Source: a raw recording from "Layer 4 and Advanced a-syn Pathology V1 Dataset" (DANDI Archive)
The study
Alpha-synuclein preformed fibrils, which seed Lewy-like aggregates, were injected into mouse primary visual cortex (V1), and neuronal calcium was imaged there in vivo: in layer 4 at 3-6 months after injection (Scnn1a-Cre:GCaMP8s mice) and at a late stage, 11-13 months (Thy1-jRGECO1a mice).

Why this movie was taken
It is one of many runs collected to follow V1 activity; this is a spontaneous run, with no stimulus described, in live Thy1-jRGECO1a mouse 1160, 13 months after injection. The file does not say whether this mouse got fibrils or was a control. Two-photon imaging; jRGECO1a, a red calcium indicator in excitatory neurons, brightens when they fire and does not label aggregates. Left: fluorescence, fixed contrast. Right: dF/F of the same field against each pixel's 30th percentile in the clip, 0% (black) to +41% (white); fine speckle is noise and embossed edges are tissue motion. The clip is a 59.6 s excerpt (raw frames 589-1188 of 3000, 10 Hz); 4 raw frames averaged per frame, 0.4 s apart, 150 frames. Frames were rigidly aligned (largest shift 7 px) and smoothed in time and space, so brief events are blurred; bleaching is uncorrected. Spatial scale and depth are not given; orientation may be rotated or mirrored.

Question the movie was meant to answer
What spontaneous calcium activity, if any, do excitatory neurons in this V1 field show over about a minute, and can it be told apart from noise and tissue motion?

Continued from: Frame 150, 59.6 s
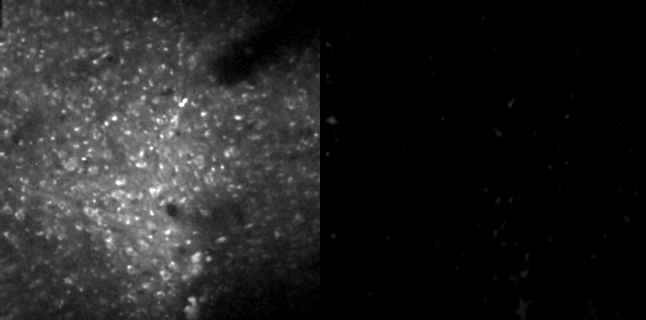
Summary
Excitatory neurons in this V1 field fire without a described stimulus, probably driven by recurrent cortical and thalamic input. Spikes admit calcium, jRGECO1a brightens, and pumps and exchangers then clear the calcium. At 0.0 s no cell was clearly active. From 1.6 s single neurons brightened at staggered times, mostly fading within one or two seconds; one corner cell stayed bright for several seconds and returned at 10.8 s and 28.8 s. Activity was densest between about 7 and 13 s, when neighbouring transients overlapped, then thinned by 17.2 s. A strong single burst at 20.4 s reopened sparse firing, from 28 to 35 s it passed among cells mostly opposite the elongated dark band, and by 38.8 s two strong signals lay on the dark-band side. Later firing was sparser. Many bursts came from the same neurons: one mid-field cell fired at 32.0, 40.8 and 53.6-54.8 s, one opposite the dark band at 2.8, 8.4, 16.4 and 58.0 s, and a corner spot at least six times. Diffuse neuropil signal rose and collapsed repeatedly by about 5%, sometimes with a focus change and sometimes without, and was nearly absent at 59.6 s.

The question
The movie answers this in large part. Sparse, mostly asynchronous somatic-type activity is present: compact signals rise 20-70% above their own baseline, stay in place, decay and recur. Of 32 such spots followed, more than half rose over 20% more than once, against about 2% of randomly chosen places. The best evidence is the two recurring neurons above; 11.6 s, where a cell near the small gap brightens as the neuropil falls; and 32.4-34.4 s, where signals outlast a tissue shift. By contrast, the flecks at 24.8 s sit largely on standing bright spots and vanish together at 26.4 s, and the edge signals at 30.8 s appear only in blurred spells, so these are probably focus and movement.

The neuropil is mixed. Changes at 7-9, 26.4 and 33-34 s come with blur and cannot be trusted. Those at 12.4-13.2, 14.0-14.4, 45.6-46.8 and 57.6 s leave fine structure equally sharp, and in sharp frames neuropil level rises modestly with somatic firing (correlation about 0.33, above time-shifted chance). Shared drive is probable there, though small depth changes without blur cannot be excluded. Weak firing cannot be excluded, especially late, when bleaching has lowered the tissue signal by about 14%. Treatment is unknown, so nothing here can be attributed to fibrils.

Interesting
1. Many compact spots stay bright throughout without transients of their own. Indicator held in lysosomes is likely, since it is reported in Thy1-jRGECO1a mice (PMC6181368), but age-related autofluorescence is possible. I am confident they persist, but unsure what they are. Emission spectra, an indicator-negative littermate and post-mortem LAMP1 staining would distinguish these.

2. A small set of neurons supplies many of the bursts. They could be intrinsically more excitable, share an active input, or simply lie best in focus. I am confident of the recurrence, not its cause. Firing rates per cell over all 3000 frames and several sessions would test whether the same cells dominate. Elsewhere, spontaneous activity and synchrony rose in somatosensory cortex nine months after fibrils (PMC8643497); only known control and fibril-injected mice could show whether that applies here.

3. Neuropil rises in focus suggest drive shared across the field, as neuropil in mouse V1 is known to vary coherently over at least 200 µm (PMC5519560). Arousal could also move the tissue and so link the two. My confidence is moderate. Pupil or running records, with volume imaging to follow depth, would separate them.

4. A few neurons stay bright unusually long, such as the corner cell at 2.4-6.8 s, though jRGECO1a in such mice halves within about 0.2 s (PMC6181368). Repeated spiking is likeliest; slow calcium clearance, perhaps with age or pathology, is possible. Targeted electrical recording during imaging would separate these.

